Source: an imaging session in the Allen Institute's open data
# The picture on the screen sets how strongly running drives VIP cells

VIP interneurons in mouse visual cortex are best known for becoming active when the animal runs. In this mouse, how active they became depended on what she was looking at. At similar speeds and pupil sizes, fifteen VIP cells were more than four times as active under one familiar photograph as under another. Three of the eight photographs held down nearly the whole group, and did so through the blank gaps between flashes. When the photographs ended and the screen stayed grey, the cells were more active in the pauses between runs than they had been, on average, during running itself.

The simplest reading is that these cells have an accelerator and a brake. Running presses the first, and the pictures press the second, each with its own force. The brake is an inference: no inhibitory input was recorded, and some pictures may simply excite the cells less. All the measurements come from one session in one mouse.

## The circuit and the experiment

VIP cells, named for the vasoactive intestinal peptide they make, are inhibitory neurons that mainly inhibit other inhibitory neurons. Their chief targets are somatostatin cells, which restrain the excitatory pyramidal cells and also inhibit VIP cells in return. Other work indicates that running excites VIP cells partly through acetylcholine, although the idea that this simply frees pyramidal cells from inhibition does not hold in every visual context (Pakan and colleagues, eLife, 2016). High-contrast patterns drive somatostatin cells and suppress many VIP cells (Millman and colleagues, eLife, 2020).

The fifteen cells lay 175 µm deep in primary visual cortex, in upper layer 2/3, within a patch of about 350 by 400 µm. They carried the calcium indicator GCaMP6f and were imaged 31 times a second. "Activity" below is the percentage rise in fluorescence above baseline (ΔF/F), averaged over cells unless stated otherwise. The baseline includes a large background, so dim cells count for less than bright ones. "Events" are abrupt calcium rises, which stand for an unknown number of spikes.

The mouse, a female nearly five months old, had learned to lick for water when a repeated picture changed. She had seen these eight pictures in 19 earlier sessions. This was her first passive session with them: the spout was withdrawn and nothing could be earned. For an hour a picture appeared for 250 ms, followed by 500 ms of grey. The picture changed 356 times, typically every 9 s, and 186 flashes were left out. Five minutes of grey came before and after, and a short film, shown ten times, ended the session.

## Running brings a sparse population to life

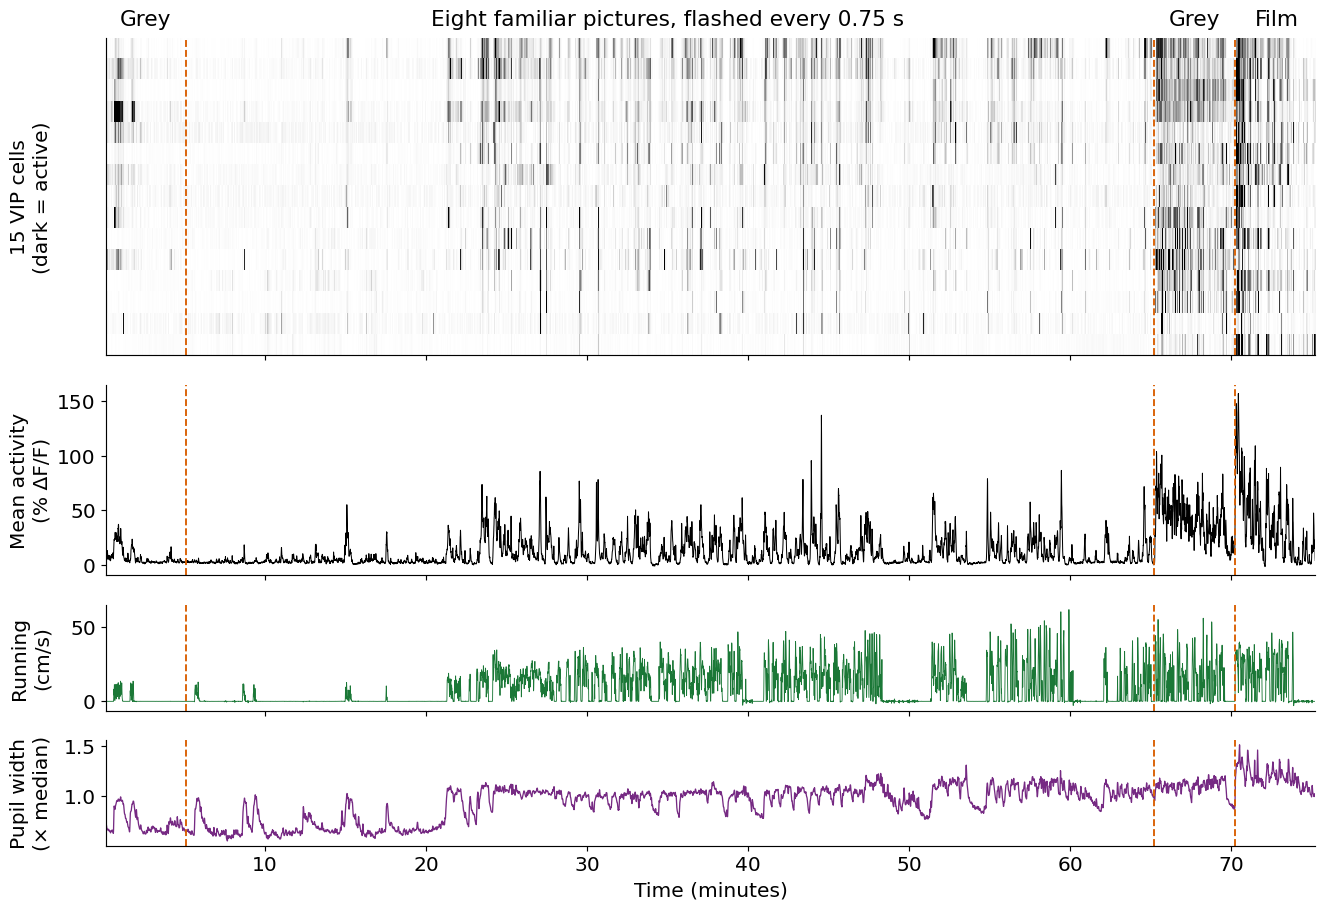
The mouse supplied her own experiment on brain state. Until minute 21 she ran for only 3% of the time that pictures were showing. Then her pupil widened by more than half, and she ran for 55% of the rest. The VIP cells, almost silent at first, came to life with her. Activity averaged 3.7% when she was still and 19% when she ran. Fourteen of the fifteen cells followed running speed, with correlations from 0.11 to 0.63.

A wide pupil was not enough. When she stood still with her pupil nearly as wide as in running, activity was only 4.2%. Running predicted 42% of the variation in population activity in held-out stretches of the hour, or half that without the busiest cell. Pupil size predicted 21% alone and added nothing to running. This fits an input tied to locomotion, such as the cholinergic drive described by others.

The work was shared unequally. The median cell produced 1.8 events a minute. The busiest produced 52 and supplied 58% of the summed event amplitude, so it weighs heavily in any average. It was also one of the two brightest, and allowing for brightness its share was about a third. In half of all flash cycles no cell exceeded 30% ΔF/F.

## Three pictures take away most of the effect of running

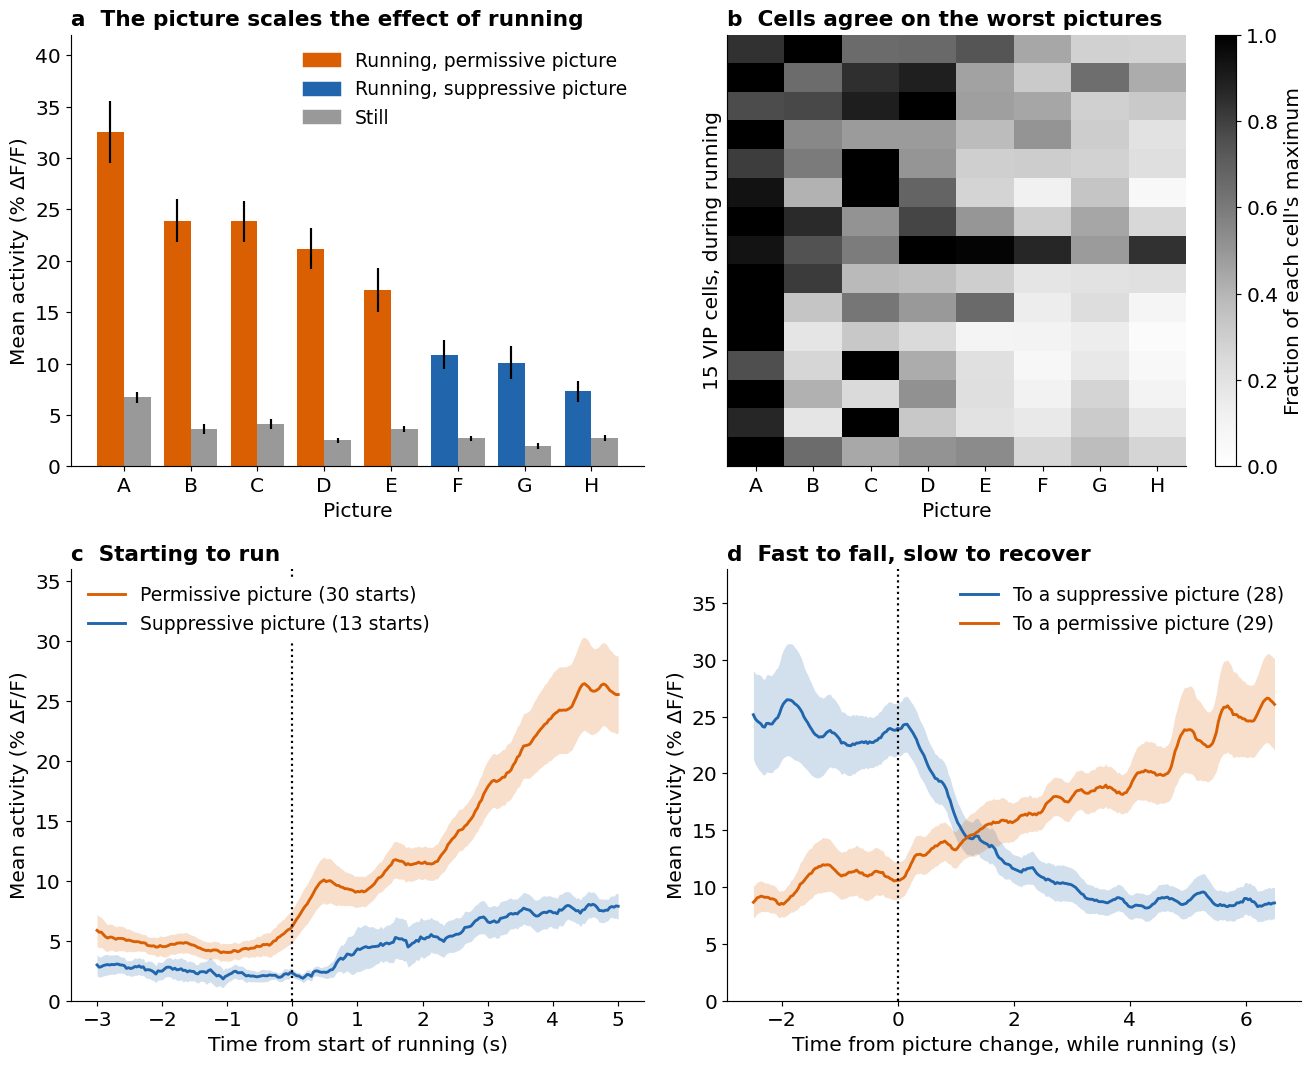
During running, activity ranged from 7% under the least effective picture to 33% under the most effective (panel a; bars and bands show standard errors). That is a 4.5-fold difference, with a 95% interval of 3.2 to 6.3. At rest the range was only 2% to 7%. Thirteen of the fifteen cells distinguished the pictures during running beyond what shuffled labels allow (p < 0.001).

The cells differed in their favourite picture but agreed on the worst. Every cell had its lowest activity under one of the same three pictures (F to H in panel b), and those three came last in both the earlier and the later half of the running data. I call them suppressive and the other five permissive, although the pictures really form a graded series. Activity during running was 9% under the suppressive pictures and 23% under the permissive ones. The median cell produced 1.4 events a minute under the first group and 5.5 under the second.

The picture scaled the response to running. When the mouse set off under a permissive picture, activity rose by 12.5 percentage points within two to four seconds. Under a suppressive picture it rose by 3.9 points (30 and 13 starts, p = 0.006; panel c), although she gained about 25 cm/s in both cases. Adding a fixed amount for each picture raised the predicted share of population activity from 42% to 51%. Letting the picture also multiply the effect of running raised it to about 57%. Single cells were much less predictable, at a median of 19%. The scaling needs no special mechanism: two inputs that simply add, followed by a steep threshold in the cell or the indicator, predicted activity just as well.

Behaviour does not explain the difference. The mouse averaged 19.8 cm/s under suppressive pictures and 20.1 cm/s under permissive ones, with the same pupil size. The range across pictures was unchanged after allowing for speed, recent running, pupil, gaze, brain movement and time in the session. Without the busiest cell it was 4% to 22%. A little screen light reached the microscope, but the difference was just as large in the grey gaps, when the screen was identical for all pictures.

A plausible mechanism is that some pictures recruit the local somatostatin cells more strongly, and these inhibit many VIP cells at once. The stray light offers a weak clue. The three suppressive pictures were the two that dimmed it most and the one that brightened it most. Its departure from the grey level, in either direction, correlated with VIP activity at −0.87. That might reflect suppression by contrast, but it rests on eight pictures, was noticed after the fact, and need not describe the part of the screen these cells saw. The pictures themselves were not available to check.

## Activity falls quickly and recovers slowly

When a suppressive picture replaced a permissive one during running, activity fell from 24% to 9%, and half of the fall took about one second (28 changes; panel d). The mouse also tended to slow down, but the fall was at least as large in the 11 cases where her speed changed little. In the opposite direction activity climbed from 11% to about 25%, taking some three seconds to get halfway and six to finish (29 changes). Changes between two permissive pictures produced no such climb.

The climb was shared. The busiest cell supplied a third of it, and the average of the other fourteen rose at least as slowly. For the same present picture and the same recent running, the previous picture still mattered at the fourth flash, or the second to third without the busiest cell. The indicator's slow decay cannot explain a slow rise, and events also built up gradually. My guess is that VIP and somatostatin cells, by inhibiting each other, tend to preserve whichever of them is currently winning. However, activity built just as slowly at the start of a run (panel c), so these cells may be slow to recruit whatever the cause.

The change itself, the very thing the mouse had been trained to report, drew almost no response. The first flash of a new picture raised activity by less than one percentage point more than later flashes of that picture, a difference that was unreliable during running and marginal at rest. The fifteen cells together told changes from repeats 51% of the time, where guessing gives 50%.

## Activity surges when the pictures stop

The largest sustained shift came when the pictures stopped, at minute 65 in the first figure. The first cells began to rise about two seconds after the last flash, roughly a second before the mouse started to run. Over the next five minutes activity averaged 41%. No five-minute stretch of pictures had exceeded 19%.

The cells now stayed active when she stopped. With the mouse still and her pupil at a similar size, activity was 32% on the grey screen and 4% during the late part of the picture hour. All fifteen cells were more active at rest on grey. Most of this rest was pauses of a few seconds between runs; in her one long stop, activity sank to 12%, against 3% in long stops during the pictures. During running at matched speed and pupil, activity was 47% on grey and 20% during the pictures. That excess was mainly a sustained rise in calcium: abrupt events were only 1.3 times as frequent, about the rate under permissive pictures.

Grey alone did not produce such a surge. The same screen at the start of the session gave only 4% at rest, when the pupil was small. In half a minute of slow running it gave 23%, little more than the 19% that permissive pictures gave at that speed. And the late activity faded from 56% in the first minute to 26% in the fifth, when the mouse also ran less. Grey may release VIP cells fully only in a strongly aroused animal, or the cells may have been rebounding from an hour of suppression. One transition cannot separate these accounts.

Nor does every natural scene suppress them. During the film, activity while running averaged 53%, and thirteen cells followed the film weakly but repeatably from one showing to the next. The first showing was the strongest, but it also came with the fastest running and a very wide pupil, so it cannot be credited to novelty.

## One cell dominates the response to a missing picture

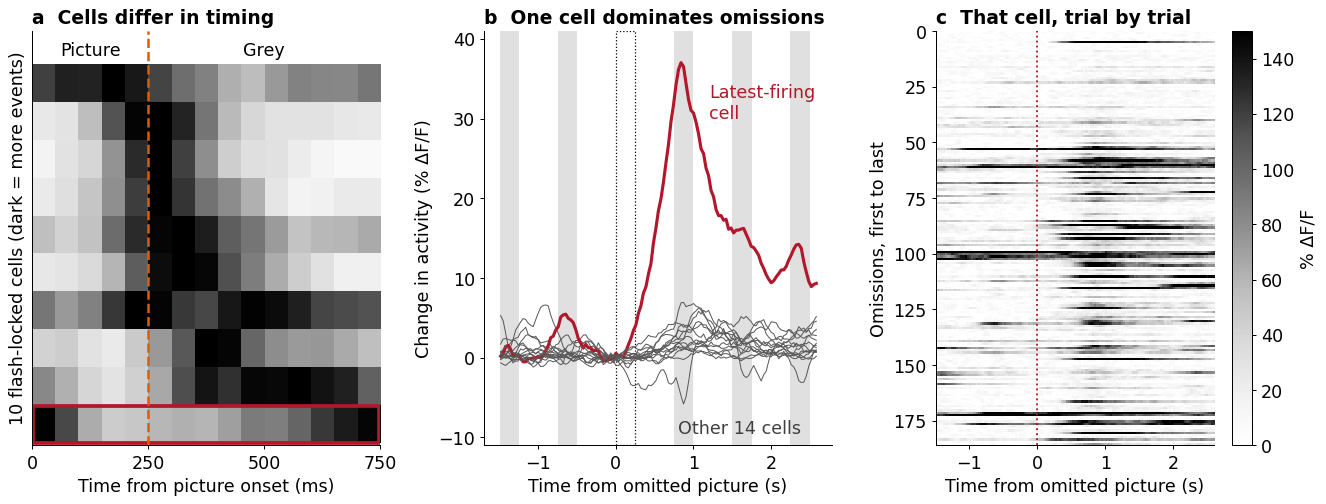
In mice performing this task with familiar pictures, VIP activity typically ramps up between flashes and ramps further when a flash is omitted (Garrett and colleagues, eLife, 2020). In this passive mouse that description fitted only a minority of cells. Ten cells had events clearly locked to the flash cycle, and their timing differed (panel a). One favoured the picture itself. Five fired around its end, with events centred 275 to 350 ms after onset. Three were centred in the middle of the gap. One, outlined in red, built up towards the next flash, and two of the five remaining cells showed a weaker ramp in their fluorescence. The population as a whole was quietest 50 to 150 ms after picture onset and most active at 250 to 300 ms, a pattern that suggests early inhibition followed by late excitation or rebound.

The late-firing cell dominated the response to omissions (panel b, where grey bands mark pictures). Nine cells rose significantly when a flash was left out. Towards the end of the lengthened gap this one averaged 28% ΔF/F more than in an ordinary cycle, and no other more than about 4%. It supplied 60% of the summed response, or nearly half allowing for brightness. Its events built gradually to a peak about 650 ms after the picture was due, reached ten times their usual level, and were cut off about 100 ms after the next picture arrived.

Even this cell responded clearly to only a third of omissions (panel c): 12% before the mouse roused at minute 21 and 41% afterwards. Once she was aroused it responded well even when she stood still. So an omission response survives without reward or licking. It need not be a signal of surprise, however. A cell that recovers from each picture until the next one stops it would behave the same way, and electrical recordings in this task have led to a similar interpretation of ramps in visual cortex (Nitzan and Buzsáki, Science Advances, 2025).

One result goes against a single lingering brake on all cells. This cell's omission response was about as large after suppressive pictures as after permissive ones (27% and 29%). It responded to only one of 22 omissions after the most suppressive picture, but the differences among pictures were not significant overall.

## Every so often the cells burst together

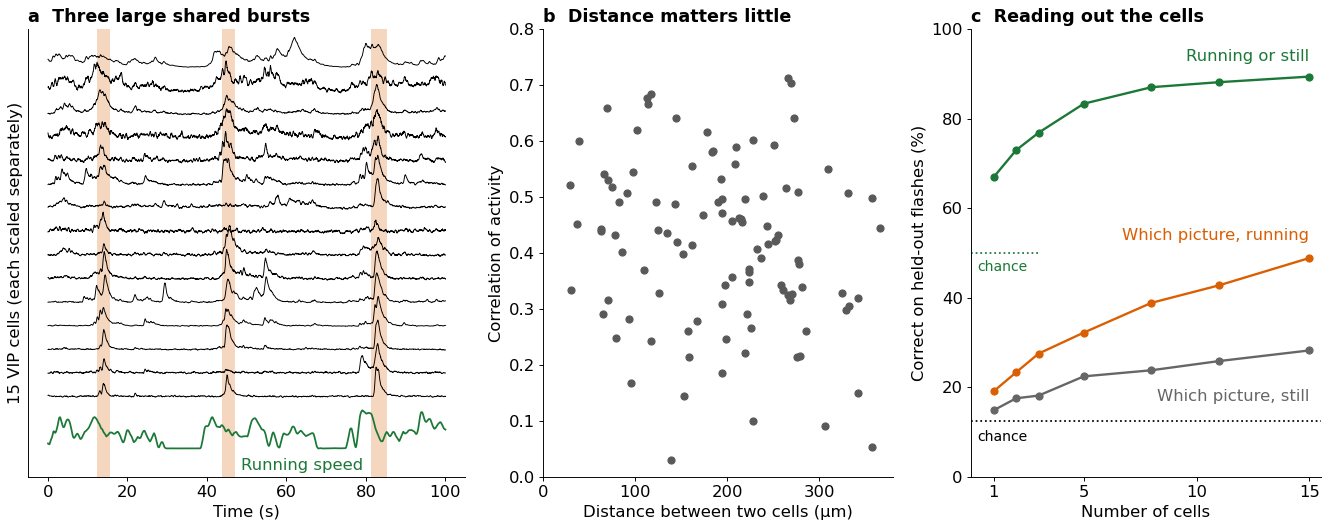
Thirty times in the hour, at least eight of the fifteen cells exceeded 30% ΔF/F at once (panel a shows three large examples). These bursts were the upper end of a continuous range of shared activity. They lasted a median of 1.5 s and at most about 4 s, and the largest recruited fourteen cells. They covered 70 flash cycles. Independent cells with the same dependence on picture and speed would have produced about two, or about nine allowing also for the preceding seconds of running. The bursts and their immediate flanks took up 3% of the hour but held 38% of the median cell's event amplitude.

All thirty bursts came during running, none in the first 2.5 s of a run, and 27 came under permissive pictures, against 20 expected from running time. Most followed neither an omission nor a change, and the pupil did not widen further as they began. Background glow cannot account for them, since the cell bodies brightened almost thirty times as much as the surrounding tissue.

The coupling spanned the whole patch (panel b). Pairs of cells correlated at 0.41 on average, and at 0.32 after allowing for running, pupil and pictures. Pairs less than 100 µm apart correlated at 0.44 and pairs more than 250 µm apart at 0.39, and the trend with distance was not significant (p = 0.09). A widely shared input could do this. So could local feedback, in which active VIP cells quieten the somatostatin cells and so free the remaining VIP cells. Both are guesses.

## A few cells report running, but the picture takes many

The cells' activity in a single grey gap was enough to tell whether the mouse was running (panel c). On held-out flashes a random cell was right 67% of the time, five cells 83% and all fifteen 89%. The signal was redundant: the busiest cell alone reached 88%, and the other fourteen without it 87%.

Information about the picture was spread more thinly. During running, one cell named the picture just shown 19% of the time, five cells 32% and all fifteen 49%, where chance is 12.5%. Accuracy was still climbing at fifteen cells. It fell to 28% when the mouse was still, and her speed and pupil alone gave only 16%.

The average of the fifteen cells gave just 24%, so a shared brake is not the whole story. Individual cells also carried their own picture preferences, probably inherited from the excitatory neurons that contact them. Running made those preferences easier to read, presumably by lifting the cells above firing threshold.

## What this adds up to

In this patch of cortex, the VIP signal for running was also a signal about the scene. The same run could produce a strong response or very little, depending on the picture shown and, for a few seconds, on the one before. If these cells relieve pyramidal cells of inhibition, as other work suggests, that relief would have been greatest when the aroused mouse faced the film, the blank screen or a permissive picture, and during the pictures some of it would have arrived in brief collective bursts. All eight pictures were familiar, so their differences presumably lie in what each placed at this spot in the visual field. Whether the suppression also needs familiarity would take the same cells viewing unfamiliar pictures to decide.

